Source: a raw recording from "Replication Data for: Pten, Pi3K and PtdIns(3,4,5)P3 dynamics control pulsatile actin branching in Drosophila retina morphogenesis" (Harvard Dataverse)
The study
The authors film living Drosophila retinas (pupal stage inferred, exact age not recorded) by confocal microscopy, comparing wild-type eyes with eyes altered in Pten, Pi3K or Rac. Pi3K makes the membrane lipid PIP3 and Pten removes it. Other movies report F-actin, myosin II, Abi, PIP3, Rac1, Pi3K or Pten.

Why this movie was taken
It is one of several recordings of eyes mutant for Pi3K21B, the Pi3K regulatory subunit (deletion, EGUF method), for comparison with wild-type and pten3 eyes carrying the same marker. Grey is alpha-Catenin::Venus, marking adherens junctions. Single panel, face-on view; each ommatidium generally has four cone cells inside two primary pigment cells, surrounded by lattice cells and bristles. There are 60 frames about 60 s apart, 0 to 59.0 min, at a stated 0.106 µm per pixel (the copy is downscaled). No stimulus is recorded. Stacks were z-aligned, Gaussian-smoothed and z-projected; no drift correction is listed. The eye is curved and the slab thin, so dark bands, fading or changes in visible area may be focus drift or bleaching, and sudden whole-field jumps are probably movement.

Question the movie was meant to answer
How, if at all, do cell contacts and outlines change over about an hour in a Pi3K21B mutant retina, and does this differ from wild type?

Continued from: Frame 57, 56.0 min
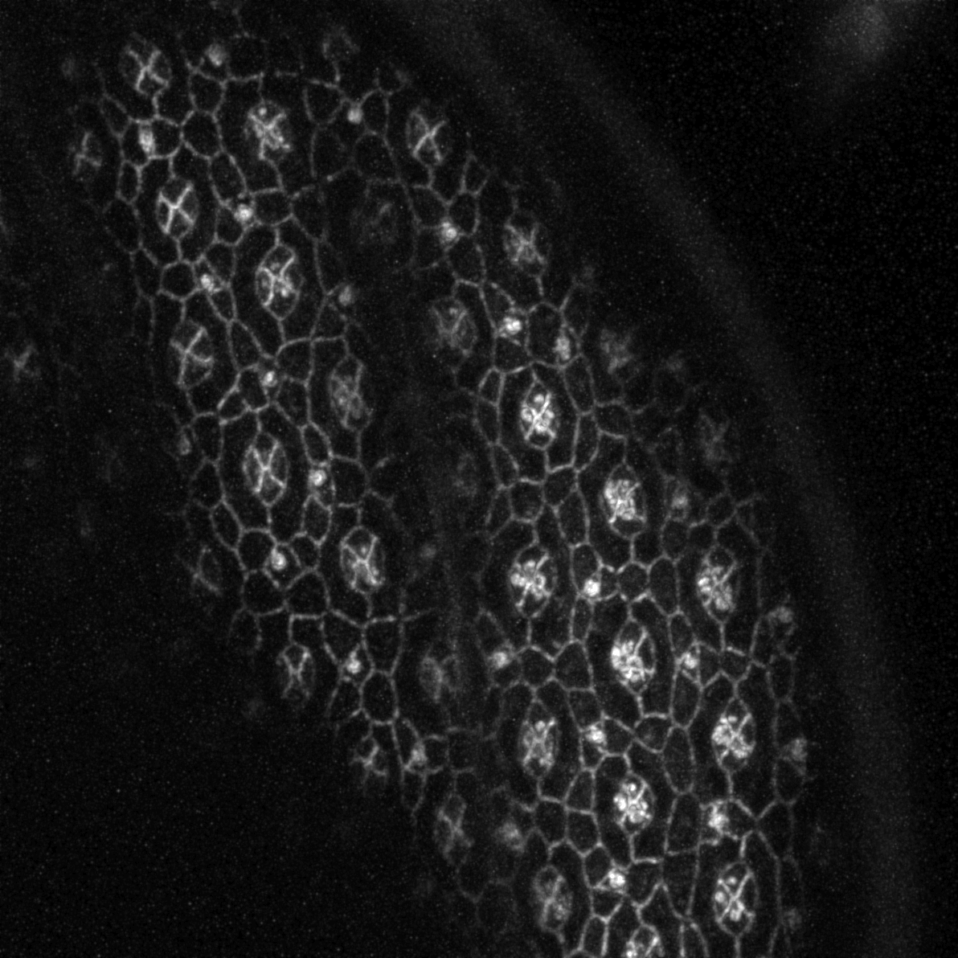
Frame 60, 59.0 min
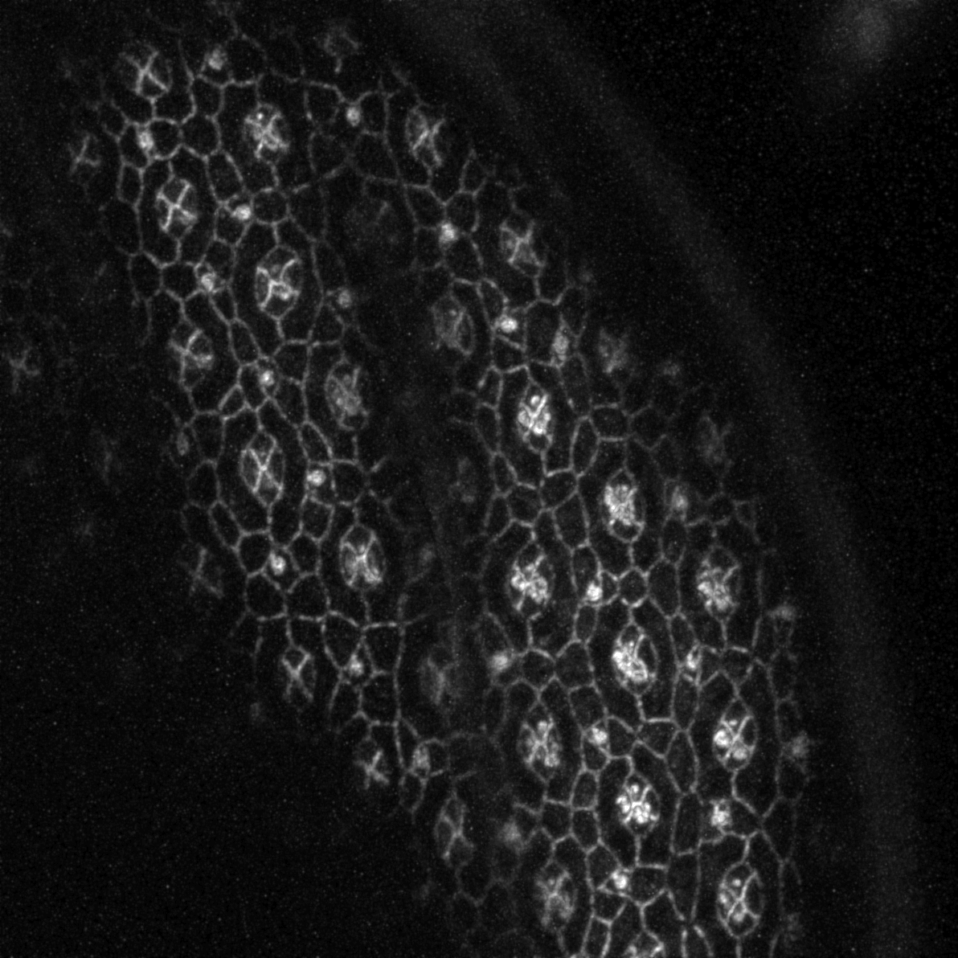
The followed lattice contact ends the hour short, fluctuating around its minimum without exchanging neighbours. The two cells still meet almost at a point between the ommatidia through 58 min. By 59 min a short edge may be parting them again, but that change is too small and too brief to call another re-extension. The pinch has not visibly gone on to separate them, perhaps because protrusion or neighbouring tension opposes further contraction. In the shallower half, the newly joined lattice cells still share a clear contact, so that exchange has held for about 15 min.

Over the hour, this Pi3K21B mutant retina kept its ommatidial pattern and continuous junctions while individual lattice contacts shortened, re-lengthened or were replaced. The three exchanges made in the deeper half in the first quarter-hour also persist, though their new edges are now short. Losing the regulatory subunit therefore abolished neither reversible remodelling nor neighbour exchange, possibly because residual Pi3K activity or PIP3-independent actomyosin control remains. PIP3, actin and myosin are unlabelled here, and a few contacts cannot establish a tissue-wide rate; a difference from wild type needs measured contact lengths in matched movies. The sharper cone outlines near the lower end of the shallower half probably reflect depth.

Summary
Pupal eye cells hold their lattice through adherens junctions, where alpha-Catenin connects E-cadherin to actomyosin. In other pupal eyes, cycles of contraction and growth at lattice-cell junctions are needed for normal lattice shape (PMC12848579); PIP3 probably helps set that balance. In this Pi3K21B mutant, cone cells, paired primaries, lattice cells and bristle groups kept their overall pattern from 0 to 59 min, with continuous well-focused junctions.

Individual lattice contacts kept changing, in two ways. One contact between two deeper-half ommatidia fluctuated with the same two cells attached: it shortened by 7 min, was long from about 12 to 24, short at 32, long again from about 34 to 45, about half that length at 46 to 48, and nearly a point from 54. Other contacts were replaced. In the deeper half, three sites passed through four-cell meetings and exchanged neighbours within about the first 12 min; in the shallower half, two lattice cells gained a contact at about 41 to 46 min as a bristle-group cell withdrew from the primary below. The new contacts lasted to the end. Lobed cone-group clusters, the dark strip and general dimming are better explained by sampling depth and bleaching than by junction loss.

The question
The movie answers this partly. Contacts and outlines do change over the hour: one lattice contact shortens and re-lengthens repeatedly, and at least four small neighbour exchanges occur, while the ommatidial pattern persists. Reduced Pi3K function therefore did not freeze the lattice, and I saw no junction rupture. Apparent cone-contact changes are confounded by depth.

Whether this differs from wild type is not answered. A wild-type recording with this marker also contains lattice cells meeting almost four at a point, so such sites alone are not a mutant signature. A comparison needs contact length, timing and exchange rate measured across many contacts in age-matched wild-type and pten3 movies. The force-generating molecules are unlabelled.

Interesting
First, adjoining contacts of the same lattice cell behaved differently: one only fluctuated, while at its far tip a new contact between two other lattice cells formed at about 7 min and stayed. Contacts may differ in whether a pinch reverses or resolves. I am fairly sure of the sequence, unsure it is general. Tracking many contacts with myosin II and F-actin reporters would test it.

Second, alpha-Catenin at the adjoining primary-cell tip was most enriched over nearby junctions at about 11 to 20 and 43 to 47 min, largely when the followed contact was open or starting to close, and least in the first minutes and around 54 to 56 min. It may mark load on the primary-cell edge, but it did not rise with the reopening at 35 to 40 min. Confidence is low to moderate; depth-corrected intensity and laser cutting of that edge could test it.

Third, a very small lattice cell beside a shallower-half bristle group kept its outline until about 44 min, shrank to under half its area from 32 min, and was not separately outlined from 48 min. It might have constricted apically or left the epithelium, or simply lost focus. Confidence is low; full z-stacks with membrane and caspase reporters would distinguish these.

